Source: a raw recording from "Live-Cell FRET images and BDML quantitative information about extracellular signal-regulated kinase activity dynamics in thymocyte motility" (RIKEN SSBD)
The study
The authors use two-photon imaging of T-lineage cells from Lck-EKAREV-NLS mice, which carry a nuclear FRET biosensor of ERK activity, to study ERK activity and cell movement in lymph node, an explanted thymic lobe and thymic slices.

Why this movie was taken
It is one of several recordings of resident thymocytes in the cortex of living vibratome slices of mouse thymus; no treatment is recorded. Both panels show the same field, 127 µm wide (0.248 µm per pixel, enlarged from 0.497). Left: green, biosensor (CFP + FRET); magenta, red channel (tdKeima in non-T cells, and autofluorescence); blue, probably collagen second harmonic; white, autofluorescent cells. Right: FRET/CFP ratio, blue (1.15, lower ERK activity) through green and yellow to red (1.84, higher); brightness follows intensity. Colours of autofluorescent bodies and dim gaps do not report ERK; the scale is not comparable between movies. Channel identities are inferred. Excitation 840 nm; only the middle of 3 planes 3 µm apart is shown, so cells can leave the plane. 20 frames, about 15 s apart, 0 to 4.8 min, starting 6.5 min into the acquisition. Offset subtracted, spatially smoothed, fixed contrast; no drift or bleaching correction.

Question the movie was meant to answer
How do cortical thymocytes move, and how does their ERK activity vary between cells and over time?

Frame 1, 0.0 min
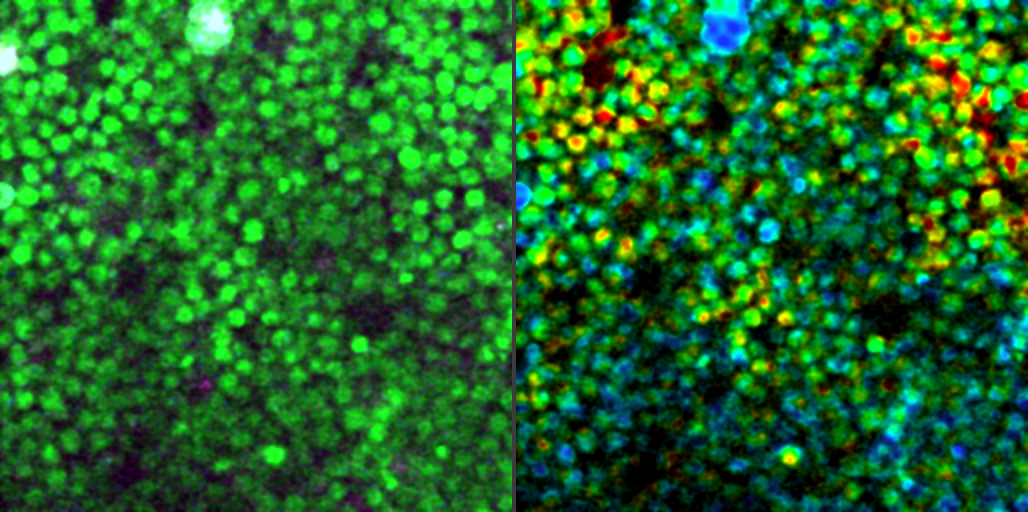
The cortex is a crowd of immature thymocytes, mostly CD4+CD8+ double-positive cells in a normal thymus, threaded through a mesh of cortical epithelial cells. Each thymocyte crawls and samples self-peptide–MHC on that mesh. T-cell receptor engagement can activate Ras–MEK–ERK, and the strength and duration of the signal help decide between survival, maturation and deletion. EKAREV-NLS sits in the nucleus and its FRET/CFP ratio rises when ERK phosphorylates it, so each round spot, about 5 µm wide, is a thymocyte nucleus; cell bodies and protrusions are unseen. The experiment asks how these cells move and whether ERK activity differs between neighbours or changes within a cell.

At the start, thymocytes are packed almost nucleus to nucleus, and ERK activity is already uneven: low- and intermediate-ratio nuclei lie side by side, with higher-ratio ones scattered among them. Higher ratios gather in the two upper flanks, while the dimmer lower half reads lower. That could be local signalling, but depth or tissue optics could also contribute, and the most extreme values often fall in dim spaces between nuclei. Those spaces probably hold unlabelled stroma or out-of-plane cells. The large autofluorescent bodies, about 11 µm across, are probably macrophages; their ratio says nothing about ERK. Motility cannot yet be judged.

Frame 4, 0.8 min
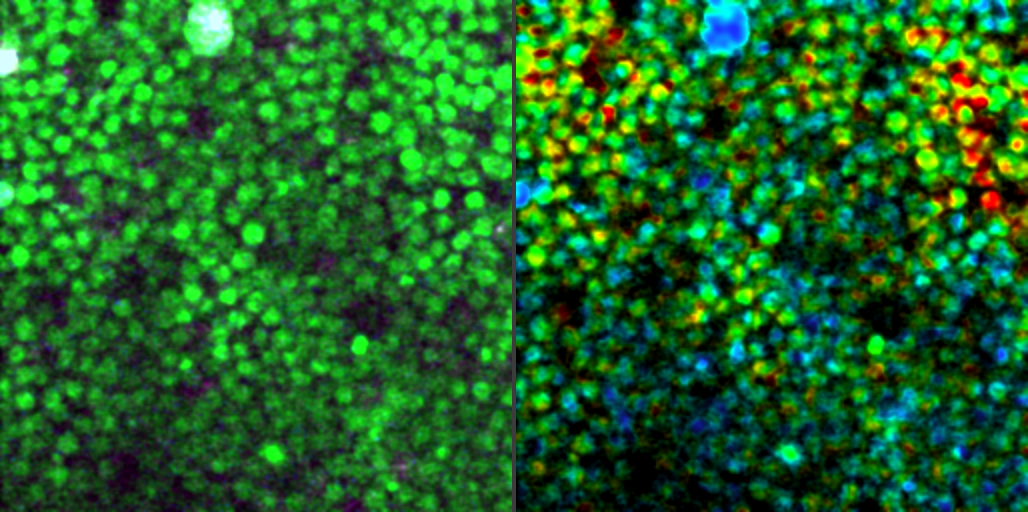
The thymocytes are reshuffling locally inside a tissue that holds nearly still. The large macrophage-like bodies and several bright nuclei stay within about half a micrometre of where they were, so slice drift is small, while the small group of nuclei near the centre of the field has changed its arrangement. Nuclei that can be followed have shifted only about 0.5 µm on average in 45 s. Thymocytes before positive selection are reported to crawl at 6–8 µm per minute (PMC4528182), which would carry them about a nuclear diameter in this time, so the trackable cells here are unusually slow; faster cells, or ones moving in depth, may have escaped the plane.

ERK activity keeps its broad pattern, highest in the upper flanks. One bright nucleus at the lower edge of the right-hand high-ratio area barely moves, and its ratio, intermediate to high until now, jumps in this last frame. This could be ERK activation in a cell held in contact with stroma, but the contact is unseen and one frame is not proof. Other stationary nuclei, including the isolated bright one low in the field, rise and fall between frames, so most small changes cannot yet be separated from noise.

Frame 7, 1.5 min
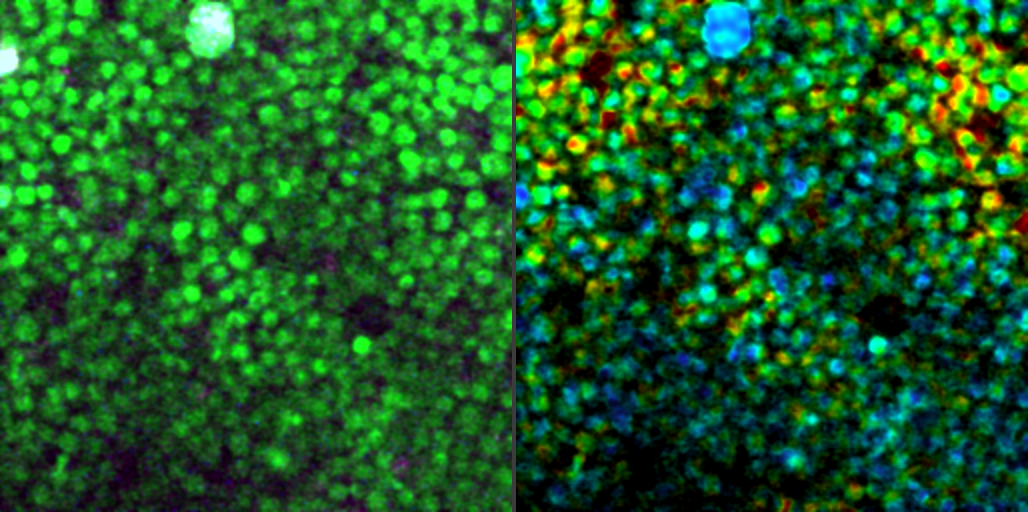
The thymocytes keep making small movements, partly in depth, while the slice hardly slides. The brightest nuclei near the centre have been in view from the start and hold position. In the lower part of the central group, a nucleus that first showed faintly at about 0.5 min has grown steadily clearer, while its neighbour shrinks to a narrow sliver; cells crossing the focal plane would look like this. The isolated bright nucleus low in the field dims from about 0.8 min with only 1–2 µm of sideways shift, and it too probably slipped out of the plane, since lasting changes in biosensor amount within 45 s are unlikely. Biosensor signal is also falling gently across the field, by about a tenth so far, through bleaching or slow movement of the slice in depth, so only fading well beyond that points to a single cell.

ERK activity stays highest in the upper flanks, but the stationary nucleus whose ratio had jumped there was already back in its earlier range by 1.0 min. This weakens the idea of sustained activation: it was a very brief pulse or noise. The bright nucleus beside the dark, roughly 10 µm gap also stays put, yet its ratio drops at 1.5 min; one low frame does not establish ERK shutdown. The gap persists as thymocytes shift around it, fitting an unlabelled stromal cell or macrophage.

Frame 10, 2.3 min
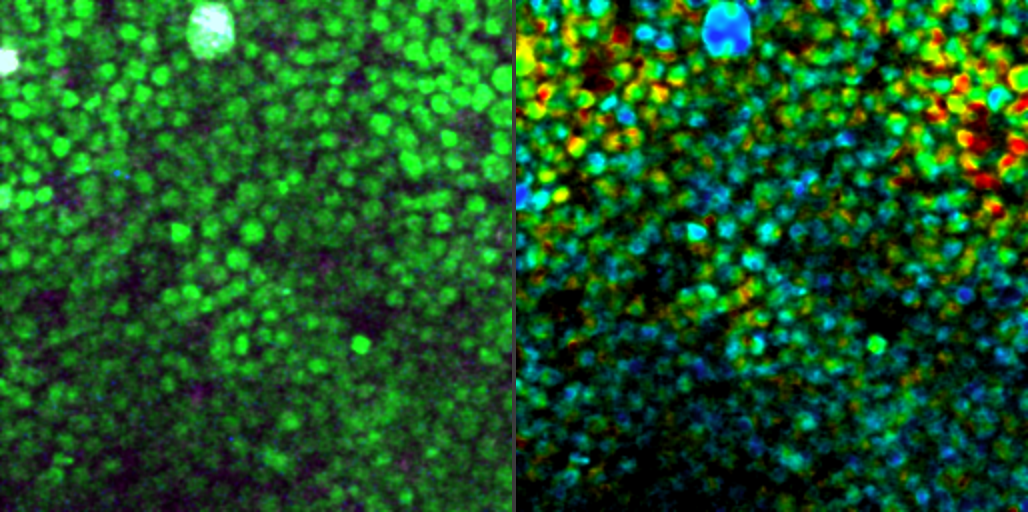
Neighbouring thymocytes keep different ERK levels while most nuclei barely travel. One nucleus in the upper-left flank, below the high-ratio cluster, stays put and reads intermediate-high to high in every frame, while bright nuclei nearer the centre stay low to intermediate. A difference that outlasts the flicker probably reflects cell-to-cell variation in ERK activity, perhaps from differing TCR or other input, which is unseen here.

Changes within single cells are less convincing. The nucleus beside the dark gap stays low through 2.0 min, then returns to intermediate at 2.3 min without moving, so the earlier drop was not lasting ERK shutdown. Two stationary central nuclei both dip at 2.0 min and partly recover within 15 s. Such a quick shared swing is more likely measurement noise than kinase and phosphatase turnover.

Lower down in the central group, the nucleus that had been emerging is brightest at 1.8 min and looks elongated by 2.3 min, almost in place; it probably rose into the focal plane and is now deformed or overlapped by a neighbour. The upper flanks remain highest.

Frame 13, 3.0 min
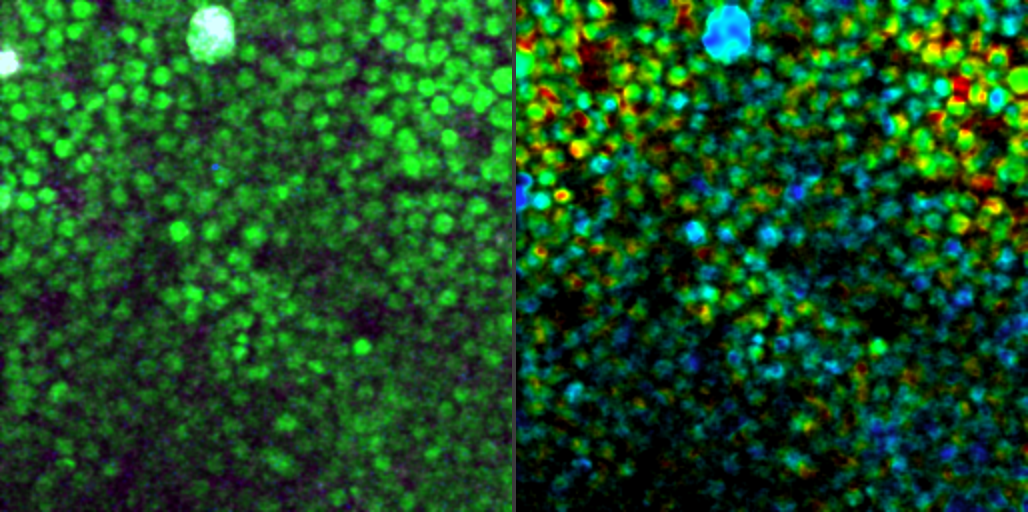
Thymocytes hold distinct ERK levels while they shuffle at close quarters. The upper-left nucleus followed earlier stays high in every frame, still in place, while the brightest central nucleus, also nearly still, stays low. That contrast strengthens the case for real differences between cells, perhaps reflecting different recent signalling histories. Rapid switching remains unproven: a bright nucleus further down the left flank goes from high to intermediate and back within about 30 s, and the one beside the dark gap dips and recovers again, more like noise than kinase and phosphatase turnover.

A bright central nucleus has faded gradually, almost in place, since about 1.8 min. Its cell may be slipping in depth, but biosensor signal across the field is by now about a fifth below the start, through bleaching or a slice slowly shifting in depth, so this fading is weak evidence of active movement. Lower in the central group, the nucleus that looked elongated at 2.3 min gains a smaller spot beside it from 2.5 min, clear at 2.8 and 3.0 min. This could be a dying thymocyte's nucleus breaking up, a deformed nucleus, or neighbouring cells cut by the plane; one plane cannot decide.

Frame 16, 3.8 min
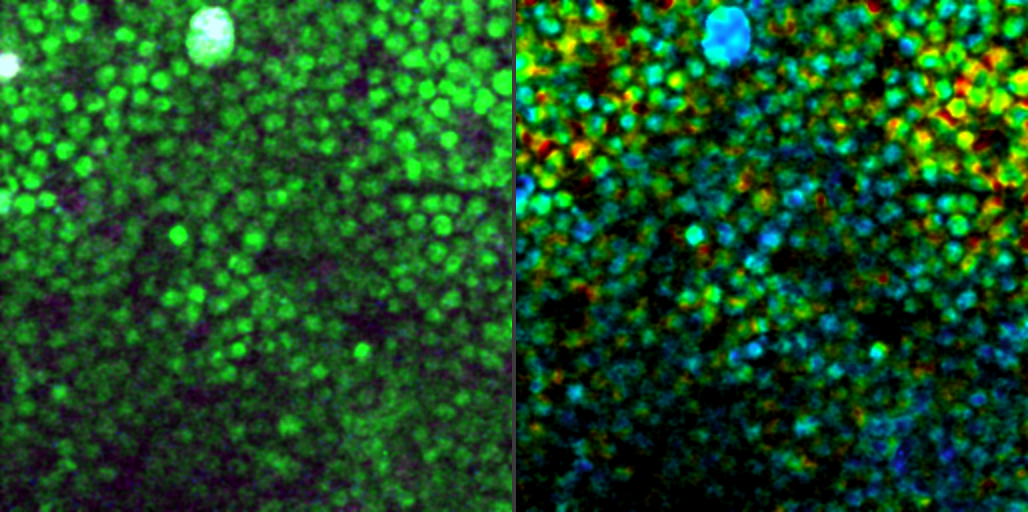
Thymocytes in the upper right flank show how hard it is to tell an ERK pulse from scatter. One bright nucleus there, fixed apart from a shared slide of about 1 µm that points to slice drift, goes from intermediate-high to high at 3.5 min and drops back by 3.8 min. It had read as high at 2.0–2.5 min, and the size of the swing is close to the usual frame-to-frame variation of a single nucleus, so a generally active cell read with noise explains it better than a discrete pulse. The nucleus beside the dark gap reads low at 3.3 and 3.5 min, then only partly recovers, so the two do not share a field-wide swing. The upper-left nucleus remains high and the brightest central one low, which still supports lasting differences between cells.

Thymocytes also shift locally: by 3.5 min three nuclei are clear, about one nuclear width apart, along a narrow dark strip, perhaps an unlabelled stromal process or vessel. In the central group, the closely spaced spots give way to a rounder nucleus, so overlapping or deformed cells now seem likelier than nuclear fragmentation.

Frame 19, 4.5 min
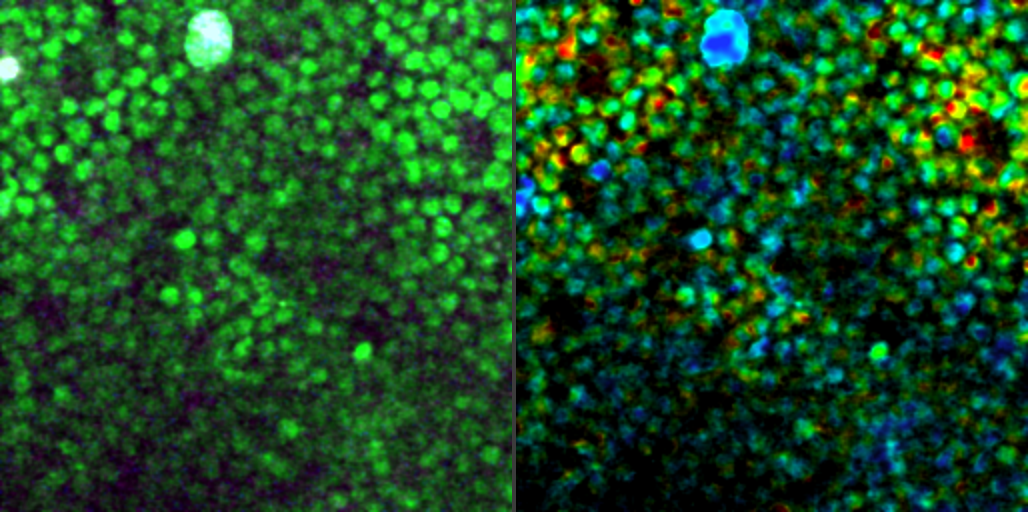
Thymocytes in the upper-left flank still give no secure case of ERK changing within one cell. A bright nucleus there falls from intermediate to low between 3.8 and 4.5 min, while its neighbour about 6 µm away, the one followed earlier, stays intermediate-high to high. But the falling nucleus has read mostly low since it became clear at about 2.0 min, and 3.8 min was its highest reading, so this looks like a low-ERK cell returning to its usual level rather than a signal being shut off. In the upper right flank, the nucleus whose ratio swung at 3.5 min climbs again to its highest reading at 4.5 min. A genuine rise is possible, but it borders a dim gap whose ratio is unreliable.

The brightest central thymocyte, almost still until now, moves about 1.5–2 µm relative to the drifting tissue, mostly since 4.0 min. Its ratio stays low, so this movement comes without a visible ERK rise. In the central group, nuclei look narrow and curved again by 4.5 min, fitting cells squeezing past each other. One of a neighbouring pair dims as the other brightens, probably by shifting in depth. The three nuclei along the dark strip keep their row, while a fourth at its end fades.

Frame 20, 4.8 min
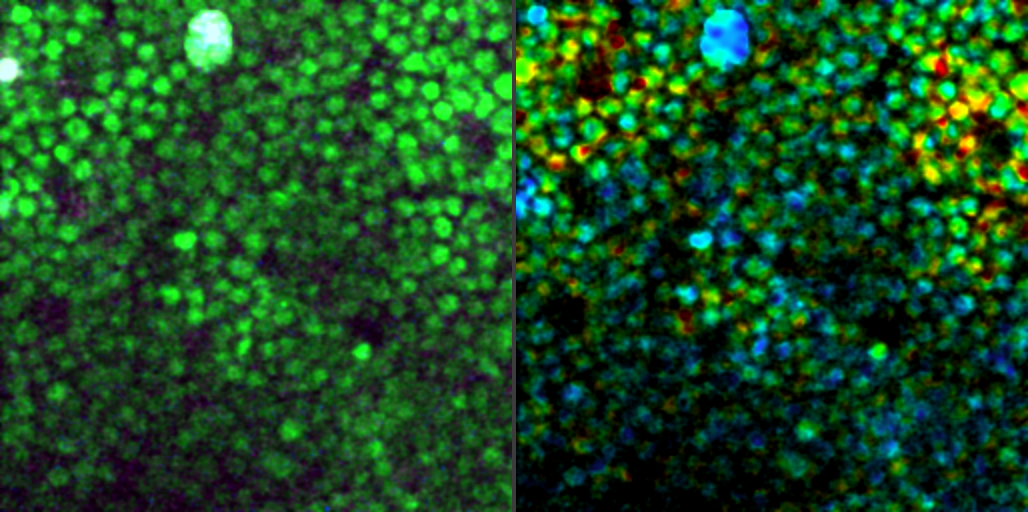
Thymocytes end the recording as they began, with neighbours at different ERK levels and little net travel: nuclei that can be followed end a median of about 1.2 µm from where they began once the slice's slide is removed. The brightest central nucleus stays low and looks broader and slightly two-lobed. Its cell may be squeezing between others after its recent move, but the nucleus was just as elongated at 1.5–1.8 min while holding still, and a second nucleus overlapping in depth could look the same. Just below, a narrow nucleus becomes brighter in the crowded central group, again fitting cells squeezing past each other or shifting in depth.

The upper-left nucleus that had dropped returns to a low-to-intermediate reading, while its high neighbour is still high. The nucleus beside the dark gap stays intermediate, and the upper flanks remain highest. Across the followed cells, a nucleus that read high in the first half of the recording also read high in the second, whereas departures from each cell's own level show almost no carry-over from one frame to the next. Frequent minute-long ERK pulses as large as the differences between cells are therefore unlikely, although rare, small or slower changes could be missed. The link between these lasting differences and TCR contacts remains a guess.

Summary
Cortical thymocytes crawl over a stromal mesh, sampling self-peptide–MHC; TCR signals can activate ERK, which EKAREV-NLS reports from each nucleus. From 0.0 to 4.8 min the thymocytes stayed tightly packed and shuffled locally, while macrophage-like bodies and nuclei shared a slide of about 2.4 µm, nearly all after 2.3 min, so slice drift. Biosensor signal also fell by about a quarter, through bleaching or the slice shifting in depth. A bright central nucleus, present from the start, stayed almost still, then moved 1.5–2 µm by 4.5 min without a visible ERK rise. The isolated nucleus low in the field had faded strongly by 1.5 min, probably leaving the plane, and a nucleus in the central group emerged from 0.5 min. Narrow, curved nuclei there at 4.5–4.8 min fit cells squeezing past each other.

ERK activity differed between neighbours throughout and read highest in the upper flanks. One upper-left nucleus stayed high to the end while the bright central one read low to intermediate. Changes within single nuclei mostly reversed within 15–45 s and looked like scatter.

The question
The movie answers this partly. Nuclei that could be followed moved little: about 0.6 µm in a minute and a median of 1.2 µm net after subtracting drift, far below the 6–8 µm per minute reported for thymocytes before positive selection (PMC4528182). Only about four in ten bright nuclei could be followed from start to end, so fast cells and movement in depth are under-counted. ERK activity differed lastingly between cells: levels in the first and second halves of the recording agreed closely (correlation about 0.9), and still did after the regional and brightness trends were removed. Within cells, frame-to-frame changes carried almost no memory, so frequent minute-long pulses as large as the differences between cells are unlikely; rare, small or slower changes remain possible. Among these slow cells, ERK level showed no clear relation to displacement.

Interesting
1. A thymocyte nucleus stays beside the same dark, roughly 10 µm gap throughout, within about 1 µm once drift is removed. The cell may be held by an unlabelled macrophage or stromal cell, or simply be confined by packing, as most neighbours also hold still. Confidence: high for the position, low for attachment. Test: label macrophages and cortical epithelium, and follow contact times in 3D.

2. ERK readings remain highest in both upper flanks, and brighter nuclei tend to read higher. Local ligands or different thymocyte stages could set ERK there, but depth or scattering could mimic it. Confidence: high for the pattern, low for biology. Test: image a non-phosphorylatable sensor or add a MEK inhibitor, then stain for pERK and stage markers.

3. Neighbouring thymocytes keep their own ERK level for minutes, while no convincing switch is seen. Each cell's level may integrate its recent signalling or reflect its stage, though fixed optical or sensor differences could add to it. Confidence: high that the readings persist, moderate that they are ERK. Test: follow the same cells for 30 min or more in 3D, then inhibit MEK and see whether the differences collapse.

